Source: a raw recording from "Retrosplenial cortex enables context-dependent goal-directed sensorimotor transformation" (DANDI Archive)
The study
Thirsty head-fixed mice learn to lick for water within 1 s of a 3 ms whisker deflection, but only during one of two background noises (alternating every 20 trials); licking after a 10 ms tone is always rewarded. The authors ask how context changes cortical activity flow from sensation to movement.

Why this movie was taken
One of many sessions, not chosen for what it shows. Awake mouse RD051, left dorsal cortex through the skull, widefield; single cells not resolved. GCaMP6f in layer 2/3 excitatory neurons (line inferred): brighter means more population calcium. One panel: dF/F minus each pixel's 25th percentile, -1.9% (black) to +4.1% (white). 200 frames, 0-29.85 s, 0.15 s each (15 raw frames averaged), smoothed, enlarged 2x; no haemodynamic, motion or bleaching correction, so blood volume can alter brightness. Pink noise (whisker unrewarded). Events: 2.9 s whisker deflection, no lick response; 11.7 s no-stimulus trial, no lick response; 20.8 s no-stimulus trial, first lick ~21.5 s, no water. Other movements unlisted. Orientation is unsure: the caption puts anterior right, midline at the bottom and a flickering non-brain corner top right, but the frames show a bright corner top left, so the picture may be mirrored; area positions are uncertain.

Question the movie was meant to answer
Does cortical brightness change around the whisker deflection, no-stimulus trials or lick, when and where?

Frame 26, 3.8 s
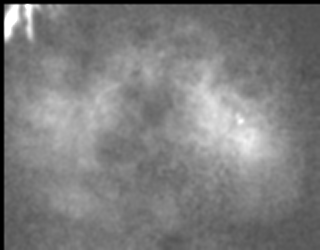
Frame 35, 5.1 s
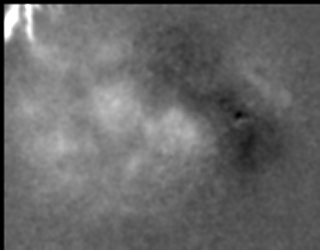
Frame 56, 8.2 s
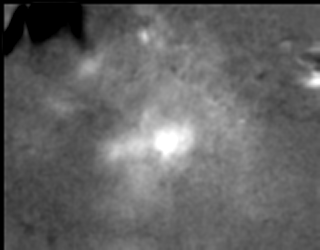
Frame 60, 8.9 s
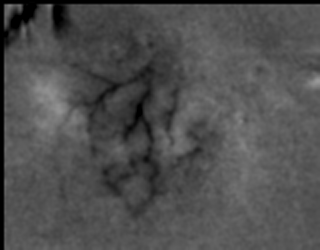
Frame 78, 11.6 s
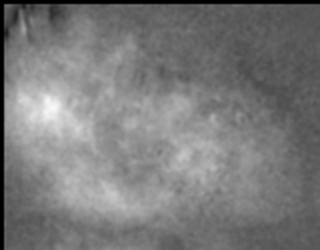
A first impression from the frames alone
A multi-second sequence seems to repeat three times: movement sign, central focus, vessel tree, lateral activation. Frames and notes: corner or edge changes at about 1.1, 7.5 and 26.6 s; central foci at 1.2-1.7, 8.2 and 26.9-27.2 s; vessel trees at 2.0-2.4, 8.9 and 28.1 s; then a lateral or anterolateral patch beside the dark core at 2.5, 10.9 and 28.5 s. A bright feature sits at the anterior edge around 1.7, 8.2 and 27.2 s, whereas at 15.8 s that edge is dark and no tree followed. Inference: one kind of movement, perhaps of a limb, may launch a fixed neural and vascular sequence, so the trees could depend on movement type and not only on local firing. The notes link trees to central activity but do not join these steps. Intervals vary and there are only three cases, chosen after viewing.

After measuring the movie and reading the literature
Three brightenings, each followed by dark vessels
Three times in one 30-second clip a mouse's brain surface brightened in its middle and about a second later the overlying blood vessels turned dark, which is most simply the usual blood-flow response to local activity; whether one kind of movement starts it could not be tested, because body movements were not scored.

The decisive tests, scored body video and reflectance imaging, could not be run. What can be said is limited to one 30 s clip with three events, plus views of other movies.

In 3 of 3 events a patch in the middle of the field brightens by about 2 %, and 0.6-1.2 s later a branching set of surface vessels turns dark and spreads into a dark core. Comparing every window with every other, without marking events, returned these episodes among the strongest recurrences. Much of that match is the vascular phase; events 1 and 2 match only weakly before the tree.

The ends of the proposed chain fail. Edge-movement patterns are not shared by the three events (mean r 0.03), and epochs resembling the second event's sign gave almost no tree. The lateral patch is no brighter after trees than at shifted times (p 0.38); it stands out only against a field that the tree darkened (p 0.025).

Tree size instead followed how far the centre rose above its surroundings: Spearman 0.94 over six movement epochs. This fits local neurovascular coupling but is a small, post hoc sample, and several results speak against a simple rule. At 18.6-18.9 s the centre reached 2.12 % with no central tree. Two same-mouse epochs gave small rises despite clear foci. Frame-by-frame coupling is modest (r 0.45). The corner moved most in two of three tree events, so a role for movement type or size is not excluded.

Dark vessels also followed licking in the two other GCaMP mice viewed (by eye), and one clear dark tree appeared in the single GFP mouse. The tree therefore needs no calcium indicator. The GFP mouse also brightened by percent-scale amounts, so the central brightening is probably, not certainly, calcium.

Processing does not explain the sequence: a fixed per-pixel percentile shifts only the zero, 0.8 px smoothing is local, and averaging 15 frames limits lag precision to 0.15 s. Black clipping flattens the deepest cores, so depths there are lower bounds. The short excerpt is why there are only three events. The lack of haemodynamic correction is what makes the vessels visible.

The source paper analyses orofacial movement and trial averages; no haemodynamic correction or such sequence appears in the passages read. The biology is established: brief body movements of head-fixed mice activate limb cortex and dilate its vessels (PMC8802326), and vessel occlusion changes GFP brightness (PMC12119086). Conclusion: most likely an ordinary activity-then-hyperaemia response in uncorrected data; a movement-specific program is not supported, and the lateral follow-on stays open.

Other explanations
1. One movement type launches a fixed neural and vascular program, beyond local activity. For: three similar episodes found blind; the non-brain corner fell by 4.0 and 2.9 in tree events 2 and 3, against 1.25 or less for non-tree falls, although it rose by about 2 after 15.8 s without a tree and fell only 0.6 in event 1. Against: margin signs not shared among trees; epochs resembling event 2's sign (15.75 s, r 0.52-0.67; same-mouse 9.5 s, r 0.56-0.62) had tree rises of only 0.04 and 0.06; trees after licks in two other mice. Margin movement size relates negatively to tree size (-0.93 to -0.99, n=6), while the corner suggests the opposite, so movement size is unresolved. About 0.1.
2. Brain motion artefact. For: movement embosses vessels in the GFP mouse (frames 150-153). Against: the main trees are uniformly dark, outlast edge changes and broaden to a core. About 0.02 for the trees; edge features probably are motion.
3. Global arousal or systemic blood change as main cause. For: field mean falls with the tree index (r -0.68). Against: dark regions differ between 9, 20.5 and 28 s. About 0.08.
4. Lateral patch as a genuine follow-on activation (independent of 1-3). For: post-tree windows match each other (r 0.69-0.78); similar patches follow dark cores in the same mouse's other session (a check frames 10-11; a check frame 104). Against: chance-level absolute brightness, lags 0.3-1.65 s, contrast with a dark neighbour. About 0.15.

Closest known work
Nearest: PMC8802326 (opened, passages by search term). Brief body motions and fidgets in head-fixed mice drive robust blood-volume rises and arterial dilation in forelimb/hindlimb somatosensory cortex, linked to neural activity. Same: movement, activity, vessel response. Differs: reflectance and measured locomotion rather than uncorrected GCaMP with unscored movement.
PMC12119086 (opened, passages). GFP fluorescence changes during behaviour attributed to vessel occlusion. Same: vascular signal without calcium indicator. Differs: V1/ACC, locomotion and visual stimuli.
Abstracts only: PMC7556878 (locomotion, arterial dilation and pyramidal calcium); PMC10592480 and PMC5003860 (joint neural and haemodynamic widefield mapping); PMC12871110 (cortical motifs around spontaneous forepaw movement).
Left as new: nothing established; only the possible later lateral patch, not above chance here.

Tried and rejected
Movement-sign matrix and margin sizes in a check: its window picked vessel frames for several events; redone with a short window and outer masks in a check. First trace script failed, fixed in a check. Fine-texture index in other movies mixes motion embossing with vessels, so trees there were judged by eye, not counted by index. The tile autocorrelation was negative in the GFP mouse too, so it is not used as support. Bright/dark map correlations are weak support because windows were hand-picked.

